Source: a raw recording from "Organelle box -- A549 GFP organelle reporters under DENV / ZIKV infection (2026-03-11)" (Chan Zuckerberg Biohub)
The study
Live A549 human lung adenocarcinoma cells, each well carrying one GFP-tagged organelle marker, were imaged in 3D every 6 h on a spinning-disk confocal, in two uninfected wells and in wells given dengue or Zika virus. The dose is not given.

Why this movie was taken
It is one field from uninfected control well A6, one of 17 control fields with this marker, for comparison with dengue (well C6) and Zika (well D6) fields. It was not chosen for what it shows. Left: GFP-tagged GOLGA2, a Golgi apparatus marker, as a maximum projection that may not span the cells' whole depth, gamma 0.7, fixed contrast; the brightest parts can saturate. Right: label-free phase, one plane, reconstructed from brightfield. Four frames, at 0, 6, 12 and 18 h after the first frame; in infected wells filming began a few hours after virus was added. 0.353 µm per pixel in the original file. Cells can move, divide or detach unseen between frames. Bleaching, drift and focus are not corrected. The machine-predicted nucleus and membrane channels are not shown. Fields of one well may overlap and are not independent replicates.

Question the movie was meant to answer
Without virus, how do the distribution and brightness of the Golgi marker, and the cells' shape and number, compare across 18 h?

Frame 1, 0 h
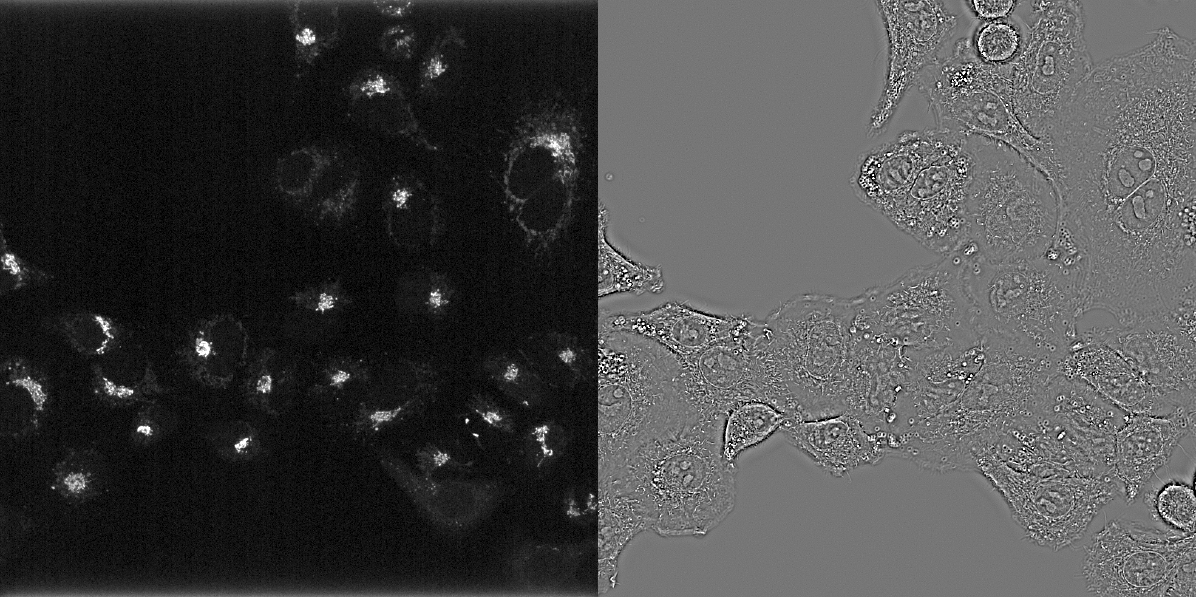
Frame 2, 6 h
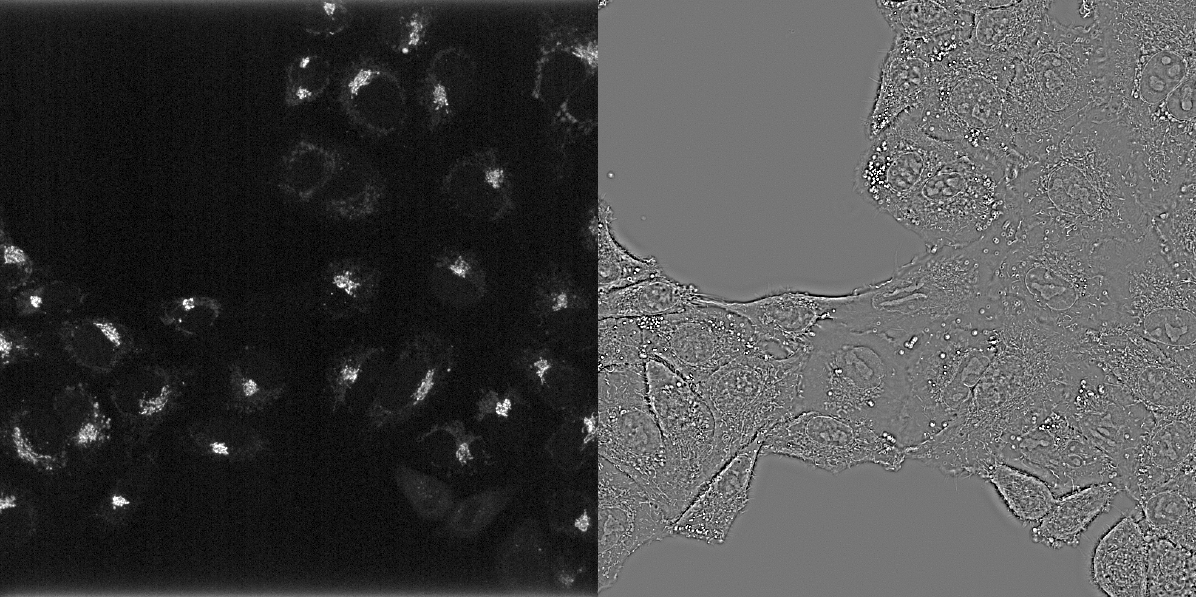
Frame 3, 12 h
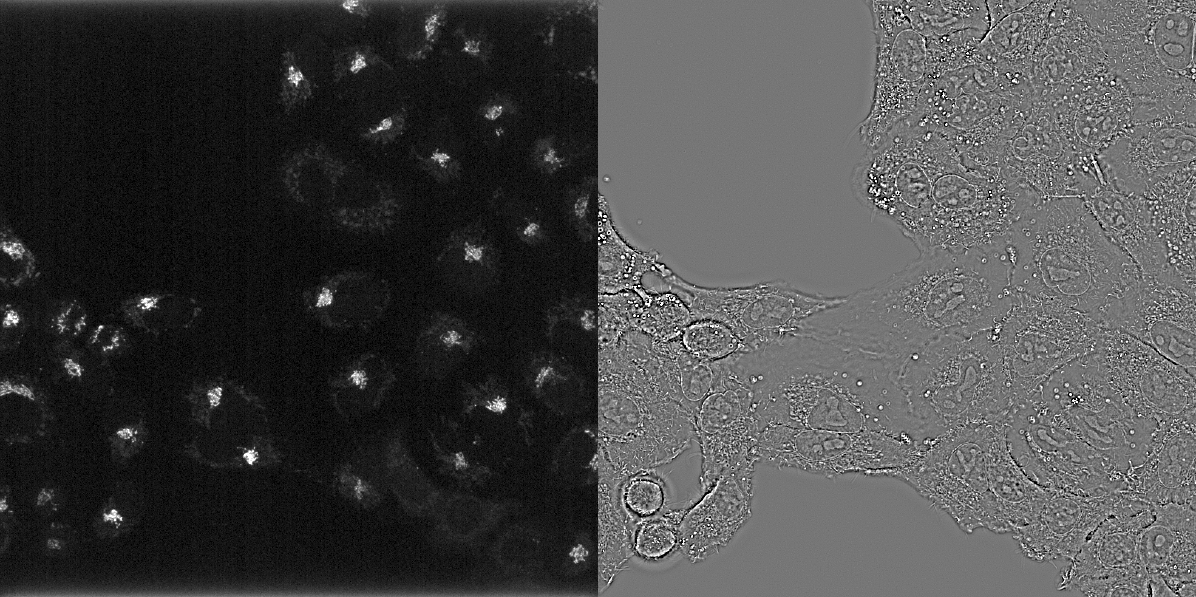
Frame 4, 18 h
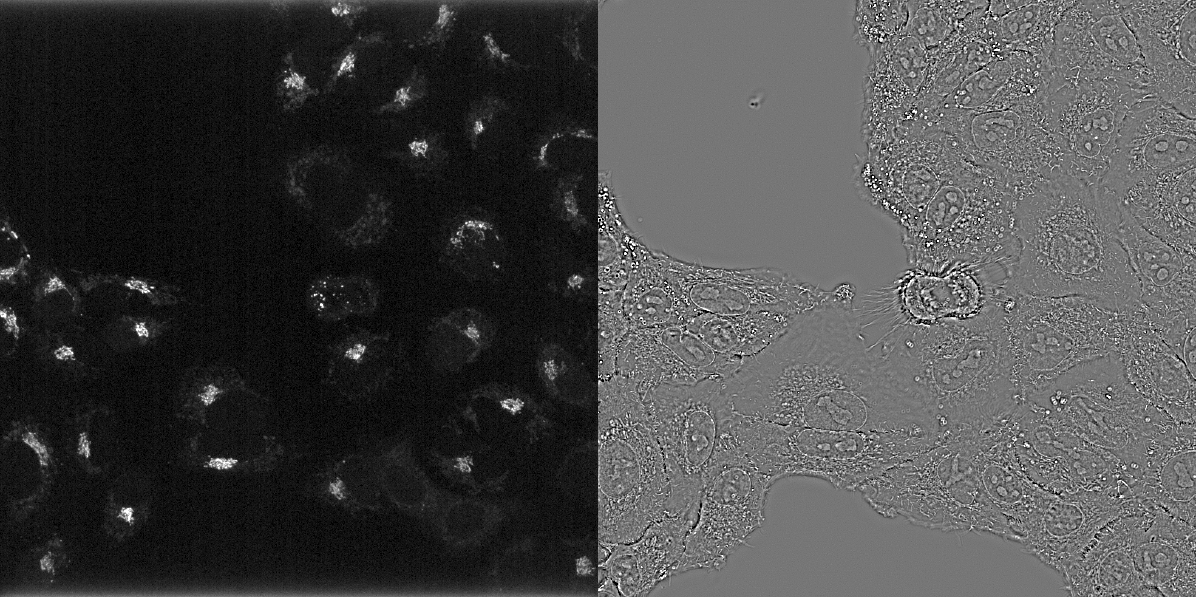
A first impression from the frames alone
Diffuse GOLGA2 persists for 18 h in a group of neighbouring cells and seems to be inherited by two daughters. Seen: one flat cell has an even, weak cytoplasmic signal with no bright Golgi at 0 h. Two smaller cells with the same pattern occupy its place at 6 h and stay diffuse at 12 and 18 h. A flat neighbour is also faint and diffuse at 0 h, and a third diffuse cell lies beside the two at 12 h. Known: GM130 normally sits on cis-Golgi membranes, and mitotic dispersal reverses within hours. Inference: these cells may be a small clone with truncated or mistargeted tag, loss of the Golgi anchor for GM130, or a truly altered Golgi. They could be mistaken for infected cells with a dispersed Golgi in the dengue and Zika wells.

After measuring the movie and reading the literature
Some reporter cells never show a bright Golgi
In this Golgi-reporter line, some cells showed only a faint, spread-out glow and no bright Golgi over 18 h, in all four wells sampled and from the first frame, so a mixed reporter population is more likely than a real change in the Golgi, though the cause was not tested.

The cause of these diffuse cells is untested: that needs endogenous GM130, a second Golgi marker, the tagged locus and an untagged well, none of which the files contain.

GM130 (GOLGA2) normally marks the cis-Golgi, and most cells here show a compact bright body. At the lower edge of this field a flat cell instead glows weakly through its cytoplasm. At 6 h two smaller, abutting cells stand in its place; at 12 and 18 h they are flat and still diffuse, as is a neighbour. The edge cell averages 10.0 above background, with a brightest spot of 29.9 against a median Golgi peak of 143; its successors have no pixel above the Golgi threshold. One division is inferred, not filmed.

Measurements pull both ways on what the glow is. With matched rings, the cytoplasm of the diffuse cells (8 readings, 5.5-10.4) lies above that of Golgi-positive cells (11 readings, 1.5-5.0), which suggests some cytoplasmic tag; their nuclei overlap, which suggests ordinary baseline fluorescence. The first cell also keeps dim puncta beside its nucleus, so 'no Golgi label at all' is too strong.

The pattern is common. I counted by eye about 24 diffuse cells at 0 h in 5 of 5 distinct fields and 4 of 4 wells, including dengue and Zika wells at their first frame. The two B6 movies count once. Of 11 cells that could be followed, 11 never showed a bright Golgi body. Against this, in the dengue field a cell with a dim Golgi crescent is followed by three diffuse cells at the same place, and a followed Zika cell has bright puncta at its side at 12 h; dengue cells could not be followed individually.

I therefore favour a mixed reporter population, with tag lost, silenced, absent or mistargeted in some cells (about 75%). How the line was made is not recorded. False-positive cells from random integration and mixed genotypes among tagged cells are in print (PMC12346671; PMC11037917). What is left as new is an example in this line.

Could the image processing produce it? A maximum projection cannot hide a bright Golgi within its depth, but could miss one outside it; sharp puncta and nuclear outlines, and Golgi captured in adjacent cells, make this unlikely. The fixed black point and the projection make absolute levels and totals approximate. Slow recovery from mitosis does not fit a pattern that precedes the division and lasts 12 h after two cells are first seen.

The practical point stands for the fields examined: a single-time count of 'dispersed Golgi' in virus wells would include cells that were diffuse at the first frame, so these should be flagged or subtracted using the controls.

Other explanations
1. Mistargeted or truncated tag (within the best explanation, about 45 of its 75 points). For: cytoplasmic ring about twice that of Golgi-positive cells. Against: flat-cell nucleus/cytoplasm ratios are mostly 0.55-0.8, with 0.92 in the neighbour at 12 h and 1.1 in the raised daughters at 6 h, so the ratio is not decisive.
2. Unlabelled cells seen by autofluorescence only (within it, about 30 points). For: nuclei overlap those of Golgi-positive cells. Against: cytoplasm does not. No untagged control.
3. True release of endogenous GM130 or an altered Golgi: about 10%. For: trace puncta, the dengue example above. Against: attached, spread cells; present in all wells.
4. Golgi outside the projected depth: about 5%. Against: sharp puncta and nuclear outlines, and captured Golgi in adjacent cells.
5. Slow reassembly after mitosis: under 3%. Diffuse before the inferred division and for 12 h from the first frame showing two cells.
6. Infection: very unlikely in uninfected wells; in the virus wells it cannot be judged, as no channel reports infection.
Remainder: unlisted causes, such as cell state or promoter silencing of another sort.

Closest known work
Nearest opened: PMC12346671 (passages): false-positive fluorescent cells from random integration in knock-in pools. Same: tag-related false signal in a pool. Differs: TSPAN8 T2A-GFP in liver cancer cells, no Golgi marker.
PMC11037917 (passages): split-mNeonGreen clones carry correct, mutated, indel and wild-type alleles. Same: tagged cells are genetically mixed. Differs: iPSCs, not GOLGA2, no diffuse Golgi-negative cells in the passages read.
PMC4058077 (passages): GRASP65-deficient mice have no quantifiable ribbon or stacking defect; the passages do not address diffuse GM130.
Not opened, search text only: PMC12075812 (imprecise knock-in repair); PMC6972958 (GM130 degradation and Golgi dispersal under stress).
Left as new: only an example of this in a GOLGA2-GFP A549 line with rough counts, and a caution for this dataset.

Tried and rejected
Brightness loss between the two near-repeat B6 acquisitions (diffuse regions 0.70-0.86, bright Golgi bands 0.83-0.89): confounded by saturation and an unknown interval. The automatic count of diffuse regions also catches nuclei and haloes, so it is not used as a cell count. An earlier comparison with the ring around Golgi bodies (median 2.9) was replaced by the matched nuclear rings of a check. My earlier suggestion that a thicker cell explains the brightness is weaker than I wrote, since a maximum projection does not add up depth. Binucleate cells with dim granular signal (main and B6) were kept apart and not counted as diffuse.

